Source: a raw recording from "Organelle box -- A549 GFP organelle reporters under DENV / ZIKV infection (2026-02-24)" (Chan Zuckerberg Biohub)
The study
Live human A549 lung adenocarcinoma cells, each well carrying one GFP-tagged organelle marker, were imaged in 3D every 6 h on a spinning-disk confocal in two uninfected wells, one dengue-infected well and one Zika-infected well per marker.

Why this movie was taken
It is one of 17 uninfected control fields for this marker, from well A4, for comparison with infected fields; it was not chosen for what it shows. Left panel: GFP-tagged ATG101, a marker for autophagosome formation sites, as a maximum projection that may not span the whole cell depth, shown with gamma 0.7; the brightest parts can saturate. Right panel: label-free phase of the same field, one plane, reconstructed from brightfield. Only 4 frames, at 0, 6, 12 and 18 h after the first frame; no clock or scale bar is printed. Scale 0.352 µm per pixel. No virus is stated for this well and no channel reports infection. Cells can move, divide or detach unseen between frames. Bleaching, drift and focus are not corrected. Fields of one well may overlap.

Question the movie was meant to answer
In uninfected cells, how are the ATG101 signal and the cells' number, shape and position arranged, and do they change over 18 h?

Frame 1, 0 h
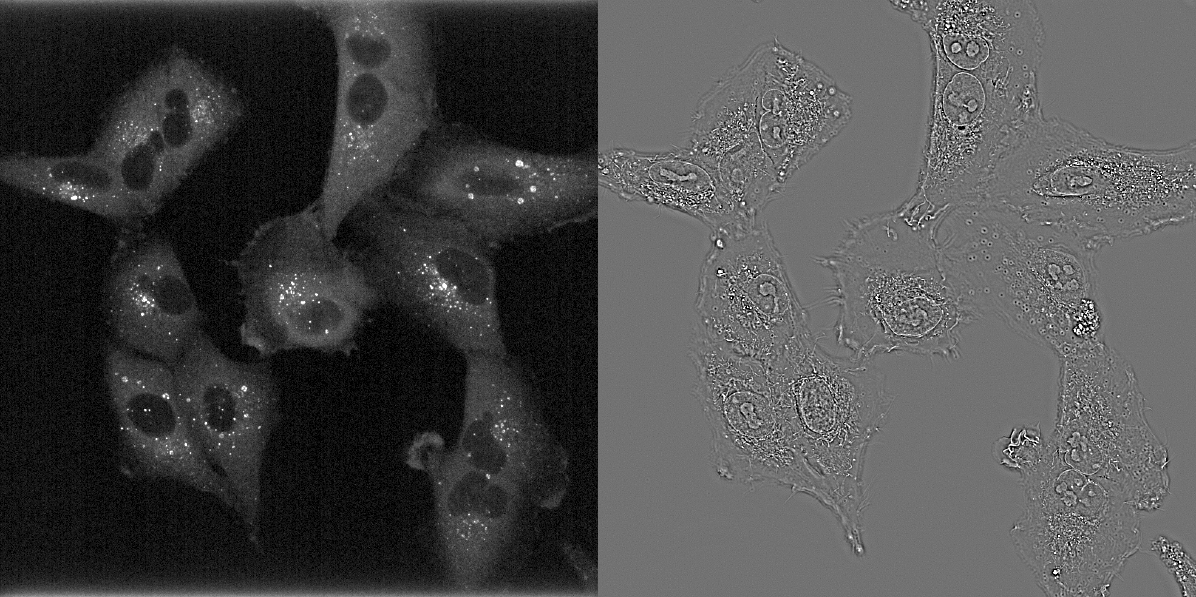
These A549 lung adenocarcinoma cells carry GFP-tagged ATG101, which binds ATG13 in the ULK1 autophagy-initiation complex, together with ULK1 and FIP200. In other work, much of this complex is dispersed in the cytosol of fed cells; starvation or damage gathers it at ER-associated sites, where it recruits the machinery that builds a phagophore. ATG13 stays at each site for only about 3 min [PMC7138195]. Six-hour sampling will therefore show how much each cell holds as puncta, not the birth and loss of individual sites. This uninfected field gives the baseline against which dengue or Zika effects can be judged.

About a dozen cells form a sparse, flat culture with open substrate and end-to-end contacts. ATG101 fills their cytoplasm and is largely excluded from nuclei, and most cells also hold puncta, often clustered beside the nucleus. The spots seen over nuclei probably lie above or below them in the projection. Some puncta are about 2 µm across or ring-like, so not all need be initiation sites; lysosomal GFP, autofluorescent granules or aggregates are alternatives. Some paired or lobed nuclei may mark binucleate cells, but a line in phase runs between the two upper-left nuclei, each with its own puncta cluster, so these may be two closely apposed cells.

One cell of the left-hand trio has a nucleus granular throughout, without the distinct nucleoli of its neighbours, which suggests condensing chromatin before mitosis. The central cell bears a ruffled, spiky edge, consistent with active protrusion or retraction, and a folded, ATG101-containing flap on the lower-right pair is probably a ruffle. A granular clump without ATG101 beside another cell is probably debris from a dead cell.

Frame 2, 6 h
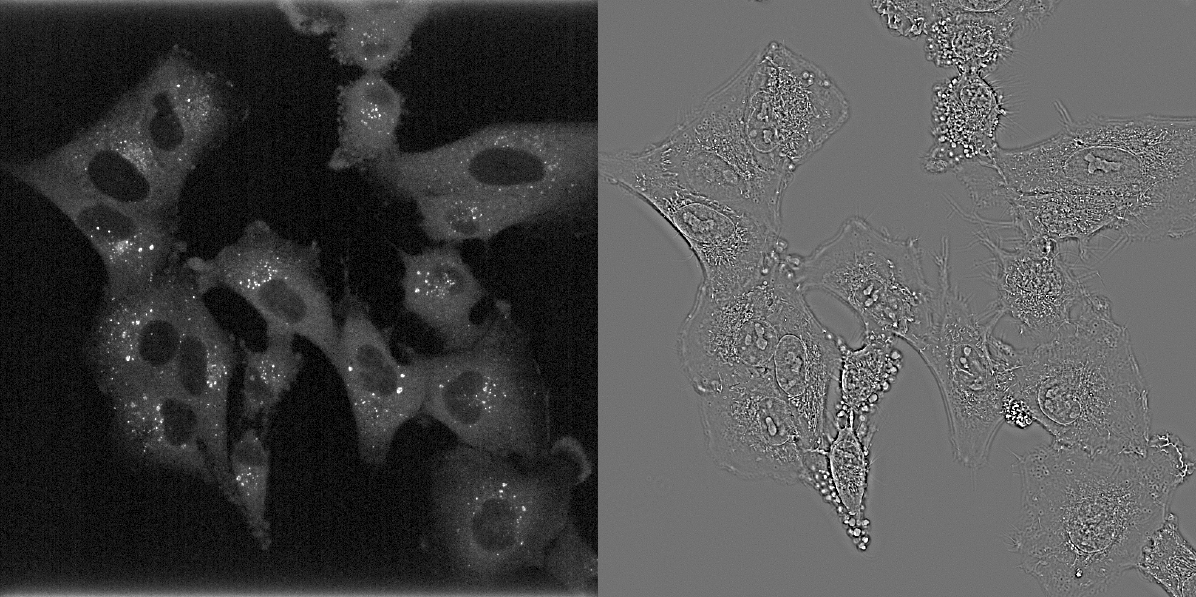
The cells have migrated, reorganised their contacts and probably begun to divide, while ATG101 has kept its arrangement: a diffuse cytoplasmic pool, nuclear exclusion and perinuclear puncta of uneven number and size. Puncta density is hardly changed, at about 22 per 1,000 µm² of cell against 23 before, so nothing suggests a field-wide shift in autophagy initiation, although puncta that came and went within 6 h would be missed. Compact cells are not consistently brighter: the beaded pair matches its flat neighbours, and the bright top cells lie where a flat cell was already bright. Expression level therefore probably differs between cells as well as thickness.

The left-hand cells now form a broader group, and what is probably the former central cell has lengthened and joined it. Two small, beaded-edged cells lie end to end beside that group, where the cell with the granular nucleus had been; they are probably its daughters respreading, although the division itself fell between frames. On the right, two more close-set cells with small, dim nuclei meet at a refractile spot and may be another young pair. At the top, a narrowly joined pair replaces a profile that already held two nuclei, so retraction of the same cells explains it as well as division does.

Visible nuclei rise from about 13 to 17, consistent with division, immigration or both. Near the lower right, a large nucleus is now granular without clear nucleoli, again suggesting approaching mitosis. The lower-right paired nuclei are no longer together, so some cells that looked binucleate may have been adjacent or overlapping.

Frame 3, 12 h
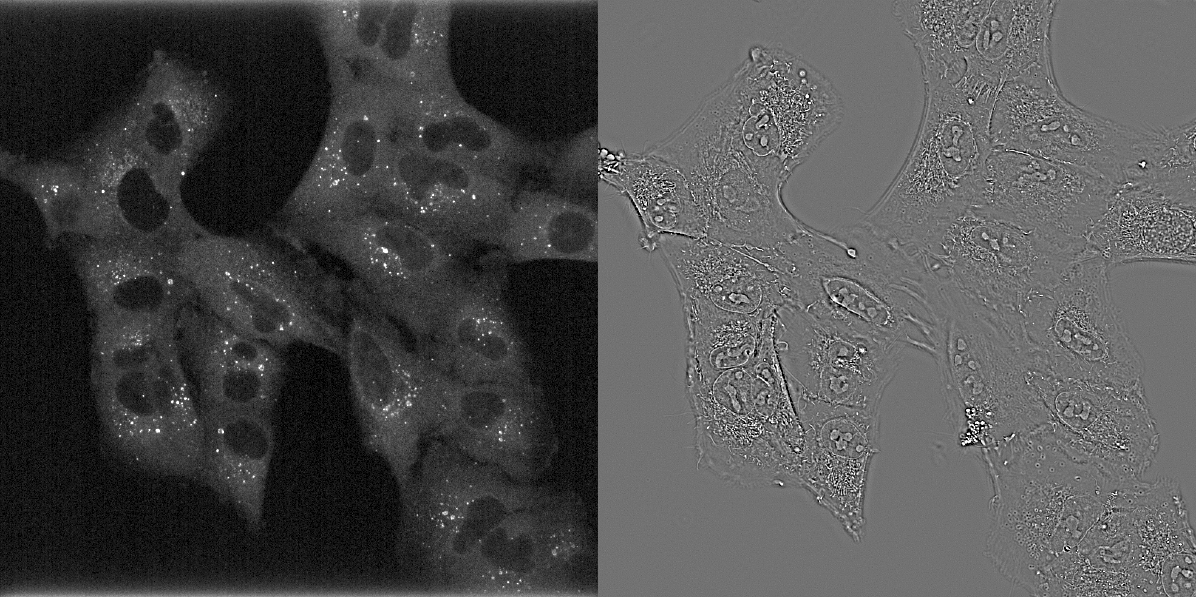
The A549 cells have spread and joined into broader sheets, closing much of the open substrate on the right, so cells now cover about 55% of the field against about 40% before. ATG101 keeps its cytosolic pool, nuclear exclusion and uneven perinuclear puncta. Visible nuclei rise to roughly 22, so division, immigration or both continue.

The two beaded cells beside the left-hand group are probably the flat, smooth-edged cells now there, and the narrowly joined pair at the top has given way to broad, contacting cells. This favours temporary rounding or retraction followed by respreading over lasting damage, and for the left-hand pair it fits daughters flattening after division. Near the lower right, two nuclei now lie where the large granular nucleus was, so that cell has probably divided too, although an incoming neighbour is possible. At the right edge another round nucleus is granular without distinct nucleoli, as expected of a cell entering mitosis. No cell is caught separating chromosomes or cleaving.

In one cell with a deeply indented nucleus, puncta gather in the hollow. The centrosome and Golgi often occupy such a site, and lysosomes gather there too, so the clustering alone cannot identify these as initiation sites. Autophagy initiation again shows no clear field-wide shift despite greater crowding: puncta number rises with cell area, and their density, about 20 per 1,000 µm², is only slightly lower.

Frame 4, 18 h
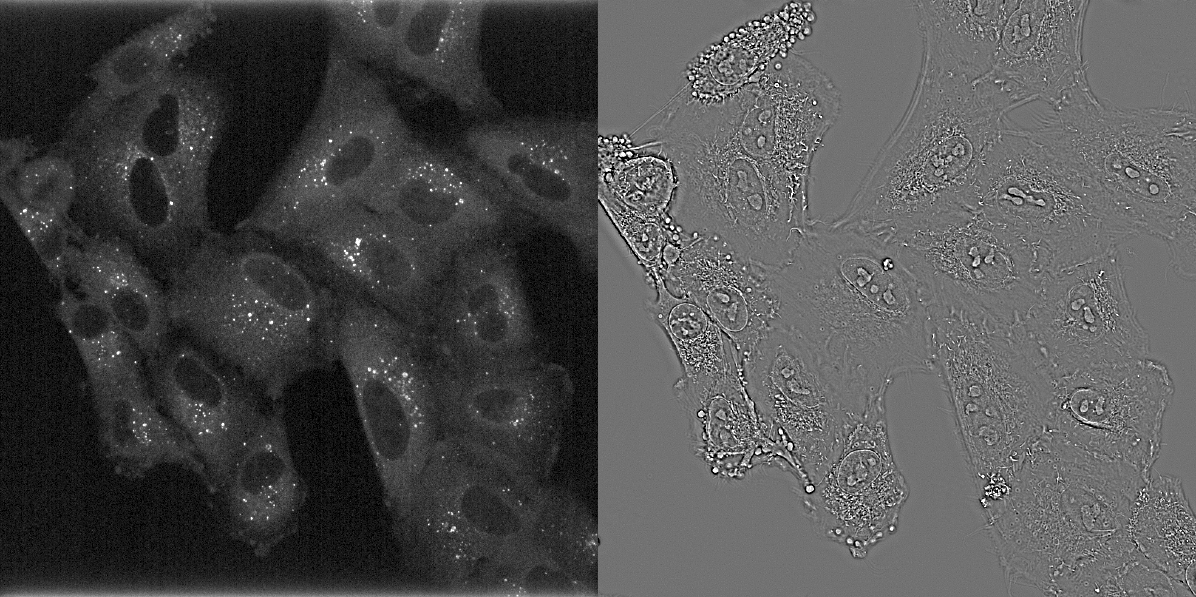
The A549 cells have diverged in shape: those on the right remain broad and flat, while several along the left margin have narrowed and developed beaded edges. Among these is a rounded cell, about 20 µm across, that is probably in mitosis: ATG101 spreads through it with no clear round nuclear void, leaving only an irregular dark bar, as expected when the nuclear envelope has broken down and condensed chromosomes exclude the protein. In other cells, autophagy initiation is repressed during mitosis [PMC7138195]; this cell still shows a few small puncta, which may lie in overlapping cytoplasm or not be initiation sites.

A beaded, elongated cell also lies at the upper left, where substrate was open. Division may explain the beading near the rounded cell, but several neighbours have interphase nuclei with nucleoli, so retraction during migration, stress or early injury is also needed. In those neighbours ATG101 still fills the cytoplasm and spares the nuclei, so they have not plainly lysed.

Contacts remain labile, with a gap opened below the top cells, while the central elongated cell has spread and its puncta are scattered beside the nucleus. Visible nuclei stay at about 22, so the net rise has paused even though division probably continues.

One mid-field cell keeps its brightest puncta beside the nucleus, reflecting either long-lived bodies or repeated assembly there. Puncta density is about 18 per 1,000 µm², a further slight fall: over 18 h it has dropped by roughly a quarter as cell area grew faster than puncta number. Spreading or fewer sites per cell could produce this, and autophagic flux remains unmeasured.

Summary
ATG101 works with ATG13, ULK1 and FIP200 to start autophagy. From other work, this complex is partly dispersed in fed cells and gathers briefly at ER-associated sites to begin a phagophore; ATG13 stays about 3 min [PMC7138195]. In every frame these A549 cells held both a diffuse cytoplasmic pool, largely excluded from interphase nuclei, and uneven puncta, often beside the nucleus.

At 0 h about a dozen cells formed a sparse, loosely connected culture, one with a granular nucleus suggesting approaching mitosis. By 6 h cells had migrated and changed partners, and a small beaded pair, probably its daughters, lay at that site. By 12 h cells there were flat and broad, sheets had closed much of the open substrate on the right, and visible nuclei had risen from about 13 to 22. Division probably contributed, with immigration possible. At 18 h the count was similar, several left-margin cells had narrowed and beaded, and one rounded cell among them was probably in mitosis. The ATG101 arrangement persisted in interphase cells.

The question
The movie answers this partly. All four frames show the ATG101 arrangement: diffuse cytoplasm, nuclear exclusion and perinuclear puncta that differ between cells. Detected puncta rose in number, but cell area rose faster, from about 39 to 63% of the field, so density fell gradually from about 23 to 18 per 1,000 µm². Three other uninfected fields also fell, so such a drift is not by itself a sign of infection. Number and position clearly changed: about 13 nuclei at 0 h, 17 at 6 h, and 22 at 12 and 18 h, with contacts remade each time. Shape changed in both directions, with beading at 6 h, spreading by 12 h and beading elsewhere at 18 h. Six-hour gaps hide most divisions and brief initiation events, most cells cannot be traced with certainty, and one field cannot represent all controls.

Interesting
1. Neighbouring uninfected cells narrowed and beaded at 6 h and again, elsewhere, at 18 h; the 6 h sites held flat cells by 12 h. One 6 h pair arose where a cell had a granular nucleus, and the 18 h group includes a rounded, probably mitotic cell, so division probably explains part of this, but not every beaded neighbour. Such reversible retraction could mimic a viral effect. Imaging every 5–10 minutes with chromatin and death dyes would test it.

2. Two nuclei, one lobed, occupy what looks like one upper-left cell body in all four frames. A line between them in phase at 0 and 6 h, and a separate puncta cluster beside each, favour two closely apposed cells over a binucleate cell. Persistence is fairly convincing, but identity is only probable. A membrane dye, DNA content and lamin staining would distinguish these.

3. Large puncta, about 2 µm across and some ring-like, mark a right-hand cell at 0 h, but the cell there at 6 h has mainly fine puncta. Large bodies may have been cleared, or the cell replaced; I have low confidence in either. Faster imaging with FIP200, WIPI2, LC3 and LAMP1, plus ULK1 inhibition and an untagged control, would identify them.

